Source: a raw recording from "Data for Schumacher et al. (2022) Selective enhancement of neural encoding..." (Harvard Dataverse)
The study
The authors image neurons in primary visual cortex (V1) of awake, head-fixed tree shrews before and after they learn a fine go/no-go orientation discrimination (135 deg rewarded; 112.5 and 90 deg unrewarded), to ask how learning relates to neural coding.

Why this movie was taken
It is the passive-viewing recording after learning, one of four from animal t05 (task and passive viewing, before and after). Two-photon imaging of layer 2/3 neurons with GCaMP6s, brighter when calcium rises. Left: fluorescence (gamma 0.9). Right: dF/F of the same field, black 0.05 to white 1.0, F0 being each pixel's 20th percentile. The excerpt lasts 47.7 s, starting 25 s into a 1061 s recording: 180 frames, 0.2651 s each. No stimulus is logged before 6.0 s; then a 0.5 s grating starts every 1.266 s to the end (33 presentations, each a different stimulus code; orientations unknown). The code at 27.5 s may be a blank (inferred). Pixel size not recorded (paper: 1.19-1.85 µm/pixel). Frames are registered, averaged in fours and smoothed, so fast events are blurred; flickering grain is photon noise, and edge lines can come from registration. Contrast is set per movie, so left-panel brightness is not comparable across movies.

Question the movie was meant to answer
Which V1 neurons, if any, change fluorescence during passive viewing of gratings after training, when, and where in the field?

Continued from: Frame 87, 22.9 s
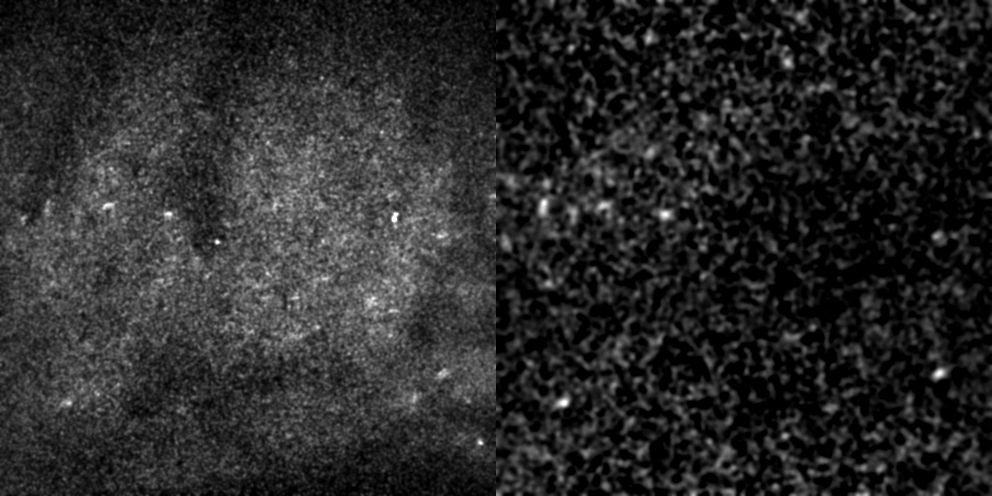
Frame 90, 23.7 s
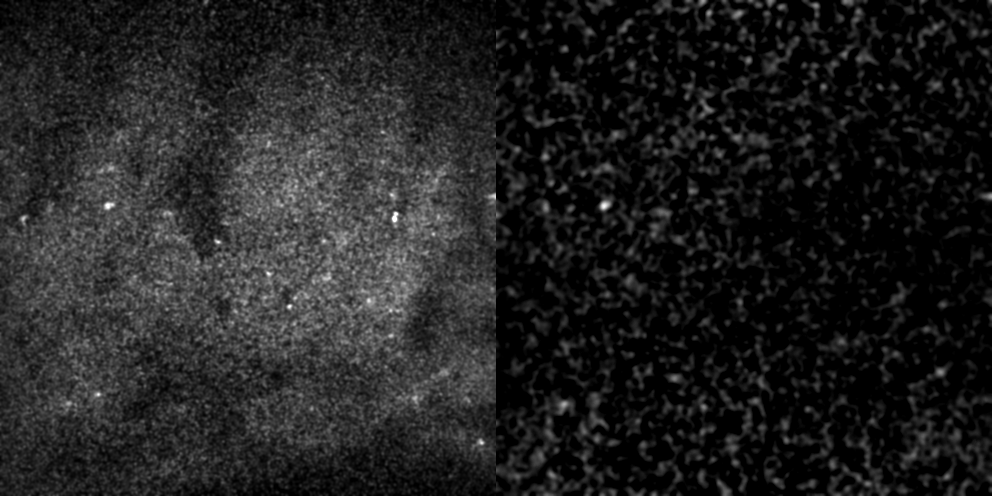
The fourteenth grating's response peaks and then fades, and one layer 2/3 neuron outlasts the rest. In the row left of the vessel shadow, the middle cell is weaker at 22.9 s, intense by 23.2 s and still strong at 23.5 s, half a second after the grating ended (about 23.0 s). Its flanking cells, already bright at 22.9 s, hold at 23.2 s, then drop and are much weaker by 23.7 s. The middle cell probably fired later or longer, and GCaMP6s's slow rise would delay its peak further.

The lower-right cell weakens from 23.2 s, while the lower-left one holds until then and fades afterwards. Diffuse neuropil signal on the left has largely gone by 23.5 s, consistent with shared synaptic activity ending before somatic calcium clears.

The tissue stays aligned, and the flanking cells take roughly half a second to three-quarters of a second to halve, a pace GCaMP6s can account for once firing stops. The fifteenth grating is only just starting (about 23.7 s), and no response to it is visible yet.

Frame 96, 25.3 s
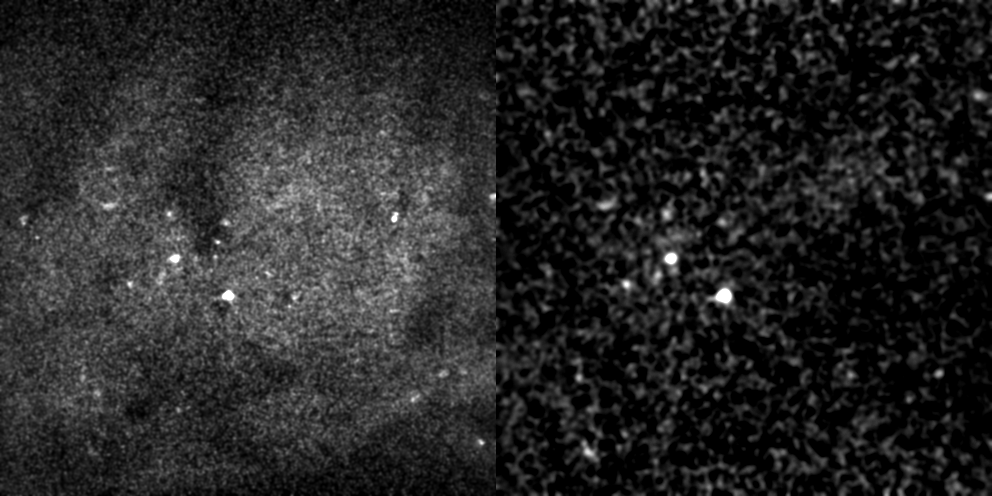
The layer 2/3 population answers two gratings in turn with nearly separate sets of cells. After the fifteenth (from about 23.7 s), the fourteenth's lingering left-hand neuron strengthens again, is intense by 24.2 s and stays strong through 24.8 s, so it was probably re-driven instead of simply clearing calcium. Two lower-right cells peak around 24.2-24.5 s, and upper-left neuropil rises briefly. By 25.3 s the left-hand neuron is faint.

The sixteenth (about 25.0 s) recruits cells around the lower end of the vessel shadow. The below-centre neuron leads slightly, already visible at 25.0 s together with a first trace of the cell left of the shadow's end; frame averaging and smoothing spread a response back by about a frame, so this does not show firing before the grating. Both are intense by 25.3 s, with weaker neighbours on both sides and local neuropil. Much of the ninth grating's group seems to have reassembled, including a cell near the far right edge. This recurrence suggests a preference for features shared by the two stimuli, though their orientations are unknown and the below-centre neuron comes up sooner this time.

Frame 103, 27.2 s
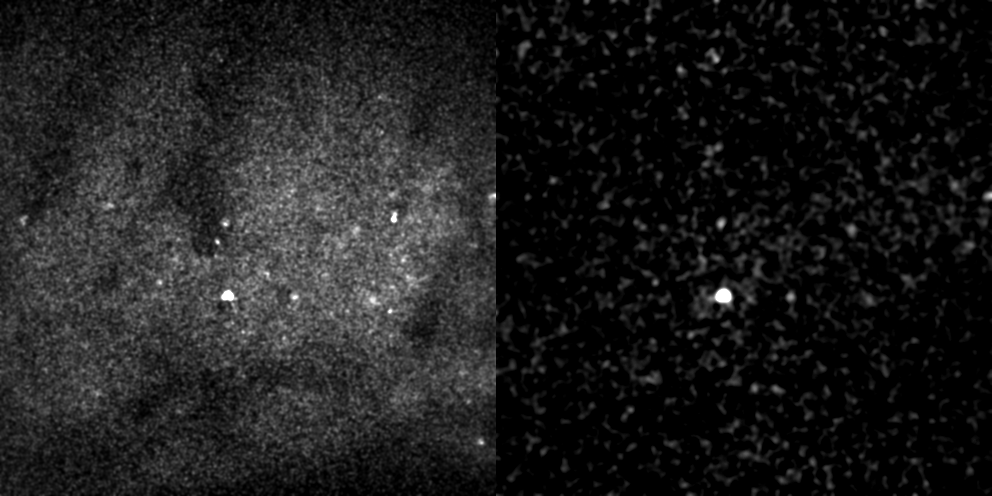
The below-centre neuron stays active across two gratings while its layer 2/3 partners change. The rest of the sixteenth grating's group peaks first: the cell left of the shadow's end holds through 25.8 s, and its lower-left neighbour strengthens until then. Upper-right neuropil and a cell near the right edge join late, the latter staying bright to about 26.6 s. The left-hand cells fall to a third or less of their peak by 26.6 s, halving in roughly 0.4-0.6 s, as GCaMP6s allows if their firing had stopped.

The seventeenth grating (about 26.3 s) probably re-drives the below-centre neuron. Its soma stays saturated in dF/F and nearly level in raw fluorescence, when clearance alone should have dimmed it, and its thin processes, lost at 25.8-26.1 s, return at 26.6-26.9 s and fade by 27.2 s, a short dendritic calcium rise. Its right-hand neighbour strengthens in parallel.

The cell right of the shadow, moderate during the sixteenth, is clearly brighter at 26.4-26.6 s and then decays. This grating may suit it better, so it is not merely the weak, late follower suggested earlier. No eighteenth presentation has begun by 27.2 s.

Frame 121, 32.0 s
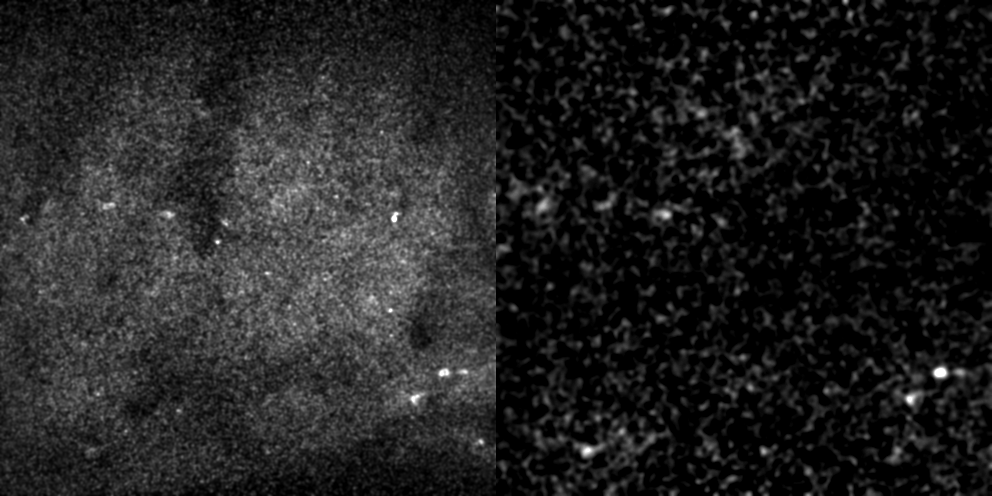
The layer 2/3 population falls nearly silent after the eighteenth presentation (about 27.5 s), then responds again to later gratings. Neither cells nor neuropil rise between 27.5 and 28.5 s, so the steady rhythm of grating responses skips a beat. This supports the idea that the code is a blank, although a grating that this field responds to weakly could look the same. Meanwhile the below-centre neuron fades from saturation to a faint trace by 28.5 s, as firing stops and GCaMP6s clears.

The nineteenth (about 28.8 s) briefly re-drives that neuron, which rises from its trace to a new peak near 29.2 s. With it, the cell below and right of centre is intense by 29.0-29.6 s, alongside weaker right-hand cells and neuropil. That cell also fired after the thirteenth, so those gratings may share features. The twentieth (about 30.1 s) brings no new group, but lower-right neuropil rises and the same cell brightens slightly at 30.4 s before dimming by 31.2 s.

By 32.0 s, the twenty-first (about 31.3 s) has probably driven the lower-right cells, a lower-left cell and cells left of the shadow. This partly resembles the fourteenth's set, though a different lower-left cell takes part. Such recurrence favours stimulus selectivity.

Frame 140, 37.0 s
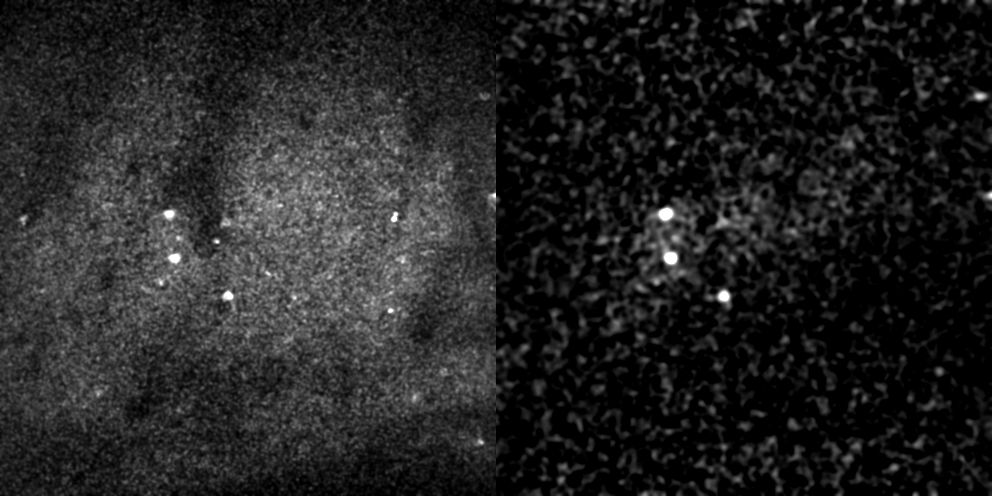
The layer 2/3 population passes from a sustained lower-right response to the group around the lower end of the vessel shadow. The main lower-right cell stays strong from 32.0 to 36.2 s, spanning several gratings, and is nearly gone by 37.0 s. That is too long for GCaMP6s clearing alone. Its fluorescence dips and recovers after the twenty-second, twenty-third and twenty-fourth gratings, most clearly from 33.8 to 34.4 s, and its partner does the same, so repeated visual firing through broad tuning probably maintains it.

After the twenty-third grating (about 33.9 s), the upper cell left of the shadow, a lower-left cell and the cell high along the shadow are active. The high cell is stronger still at 35.4 s, so the twenty-fourth (about 35.1 s) may add drive; it dims by 36.2 s as the others fade.

By 37.0 s, the twenty-fifth (about 36.4 s) has very probably recruited the two cells left of the shadow, the below-centre neuron, far-right cells and regional neuropil, closely resembling the ninth and sixteenth responses, although the lower-left member of those is missing. This third recurrence strengthens the case for stimulus selectivity. The upper left cell joins both this set and the twenty-third's, so the sets overlap.

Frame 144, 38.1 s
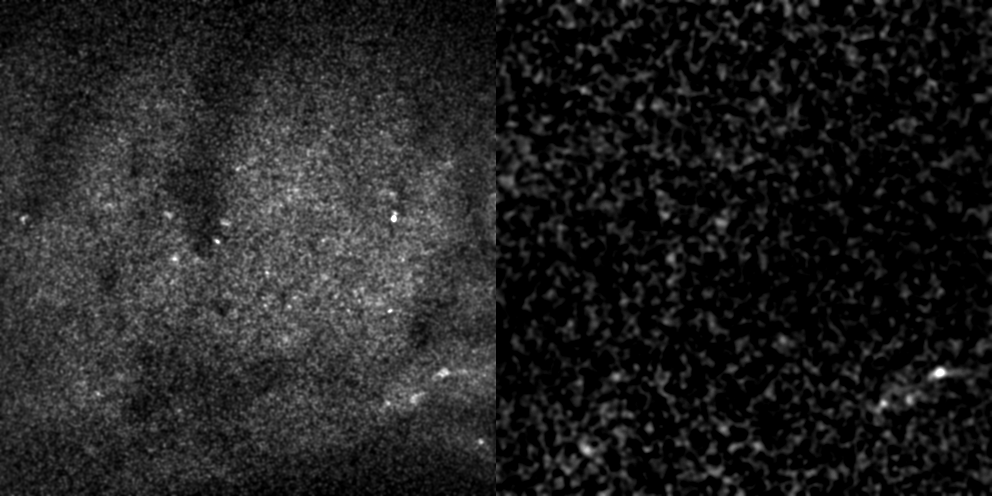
The twenty-fifth grating's response clears from layer 2/3 cell by cell, and the twenty-sixth (about 37.7 s) probably then recruits a lower-right group. The below-centre neuron fades first, dimming at 37.3 s and lost by 37.8 s, while the two cells left of the vessel shadow decline later, the lower one staying intense until 37.6 s. Far-right cells and most of the neuropil signal are gone by 37.6 s. This staggered order suggests that firing ended at different times, or that weaker transients reached the noise sooner, with synaptic and dendritic activity subsiding before somatic calcium cleared.

The main lower-right cell had fallen to baseline by 37.3 s, reappears faintly at 37.8 s and is strong at 38.1 s, with weaker neighbours and a lower-left cell. Its return from baseline indicates renewed firing. Thin streaks run through this group, perhaps neurites sharing the calcium rise; local movement is possible, although the resting puncta on the right hold steady.

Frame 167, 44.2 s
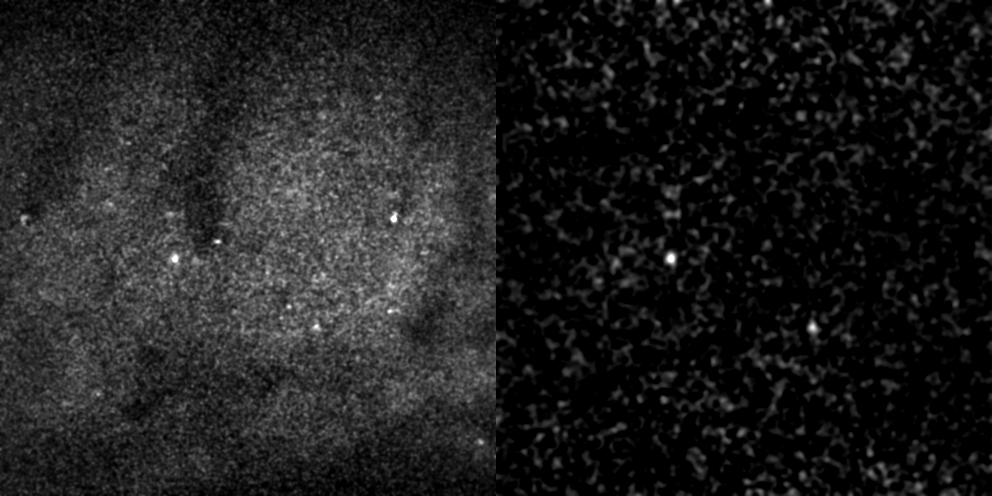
Layer 2/3 activity passes through partly separate, recurring sets. The twenty-sixth grating's lower-right cell stays bright at 39.2 s and is only faint by 40.2 s. The twenty-seventh (about 38.9 s) drives the cell high along the vessel shadow, which peaks at 39.4-39.7 s together with the upper cell left of the shadow and upper-left neuropil, and is fading by 40.2 s. The cell right of the shadow's lower end follows, peaking near 39.7 s. The first grating recruited these cells in a similar order, so the two stimuli may share features.

By 41.0 s the twenty-eighth (about 40.2 s) has probably re-driven the lower-right group, then the twenty-ninth (about 41.5 s) the cell below and right of centre, with weaker right-hand cells and neuropil. This resembles the nineteenth's response.

After the thirtieth (about 42.7 s), the cell left of the shadow's end is intense at 43.2 s, with a lower-left neighbour and a thin process, perhaps a dendrite. At 44.2 s the soma is still strong while both have faded. The twenty-ninth's cell, absent at 43.2 s, returns, showing renewed firing. The thirty-first (about 44.0 s) has just begun, so this probably starts its response, though spontaneous activity remains possible.

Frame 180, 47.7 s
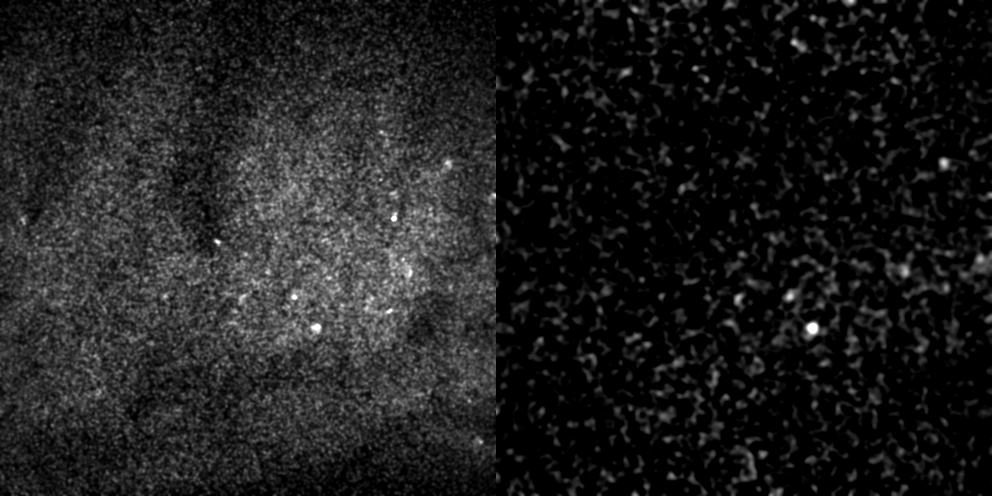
Layer 2/3 activity moves to the right as the last three gratings recruit overlapping sets. After the thirty-first (about 44.0 s), the cell left of the shadow's end is lost by 44.8 s, while the twenty-ninth's cell strengthens to saturation, so this grating very probably drives it, as the twenty-ninth did. The thirty-second (about 45.2 s) very probably drives the below-centre neuron, faint at 45.3 s and intense at 45.8 s, with two right-hand cells and nearby neuropil. The same right-hand cells accompanied it after the tenth grating. They are weaker by 46.6 s, which suggests a brief burst.

The twenty-ninth's cell, dimmed at 46.4 s, rebounds to full strength by 47.2 s after the thirty-third (about 46.5 s), joined by the below-centre neuron's right-hand neighbour and regional neuropil. By 47.7 s the neuropil and neighbour have dimmed while that soma stays strong, and an upper-right cell appears. This resembles the thirteenth grating's response, again suggesting shared stimulus features.

Passive viewing thus engages sparse, recurring sets of neurons here; without orientations or the pre-learning recording, neither tuning nor a learning effect can be inferred.

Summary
Layer 2/3 V1 neurons probably receive stimulus-selective input and share it through local circuits. Spiking admits calcium, which GCaMP6s reports with a fast rise and slower decay; cells here typically take 0.4-1.2 s to halve. Before any grating, several scattered cells and the neuropil across the whole field brightened briefly at 3.2 s, perhaps spontaneously. From about 6.1 s, small, changing sets followed the gratings. The group around the vessel shadow's lower end was prominent at 16.5, 25.3 and 37.0 s, and lower-right cells around 6.4, 10.1, 15.5, 20.5, 32-36, 38.1 and 41 s. The only presentation with no visible response was the possible blank (27.5-28.5 s), and the field ended with a right-sided set at 47.7 s.

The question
The movie answers it largely. It shows which neurons change fluorescence, when and where: cells left of the shadow and below its tip (16.5, 19.2, 25.3, 37.0 s), a separate cell below and right of centre (8.3, 11.2-13.3, 21.6, 29.6, 44.8, 47.7 s), lower-right cells (6.4, 15.5, 20.5, 32-36, 38.1 s) and the cell high along the shadow (6.4, 10.9, 35.4, 39.4 s). Field-average dF/F rises within about half a second of 31 of the 33 presentations. The exceptions are the possible blank and the eighth, whose lower-right response is masked by the seventh's decay. Visual drive is therefore very likely, and each presentation strongly raises at most about a dozen cells. Individual attributions are weaker, because gratings come faster than GCaMP6s clears, no code repeats, and frame averaging blurs onsets. Cells that seem to lead a grating do so within that blur. The tissue stays aligned to under a pixel; slight movement matters mainly around 13-14.5 s. Neither tuning nor a learning effect can be judged here. The same animal's passive recording before learning also shows grating-locked rises, so responsiveness itself does not depend on the training.

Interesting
1. The shadow-end group reassembles after the ninth, sixteenth and twenty-fifth gratings, although their codes differ; the response patterns are strongly correlated (0.78-0.93). Other sets recur too: the twelfth, twenty-sixth and twenty-eighth, the tenth and thirty-second, and the twenty-ninth and thirty-first. The cells may share a preference, perhaps orientation, across other stimulus features, or be recurrently coupled. Confidence in the recurrence is high, in the cause moderate. Decoding the codes, then comparing trial-to-trial correlations within one stimulus, would separate these.

2. The neuron below the tip stays bright through several gratings, while its thin processes brighten only briefly (visible at 19.2 s, absent at 27.2 s). Its raw fluorescence sags and recovers around the eleventh grating, so it is re-driven rather than simply slow to clear, and it may be broadly tuned. Persistence is fairly certain; the dendritic reading is tentative, since thin processes reach noise early. Longer gaps between gratings and faster, higher-magnification imaging would test it.

3. Scattered cells and neuropil co-activate at 3.2 s without a logged grating, about as strongly field-wide as after the first grating but evenly in all quarters. This may be spontaneous recurrent activity, arousal or an unlogged screen change. That it is neural is fairly likely, because the tissue stayed aligned and resting puncta were steady; its cause is unknown. Pupil, eye and screen records, plus a static-indicator control, would help.

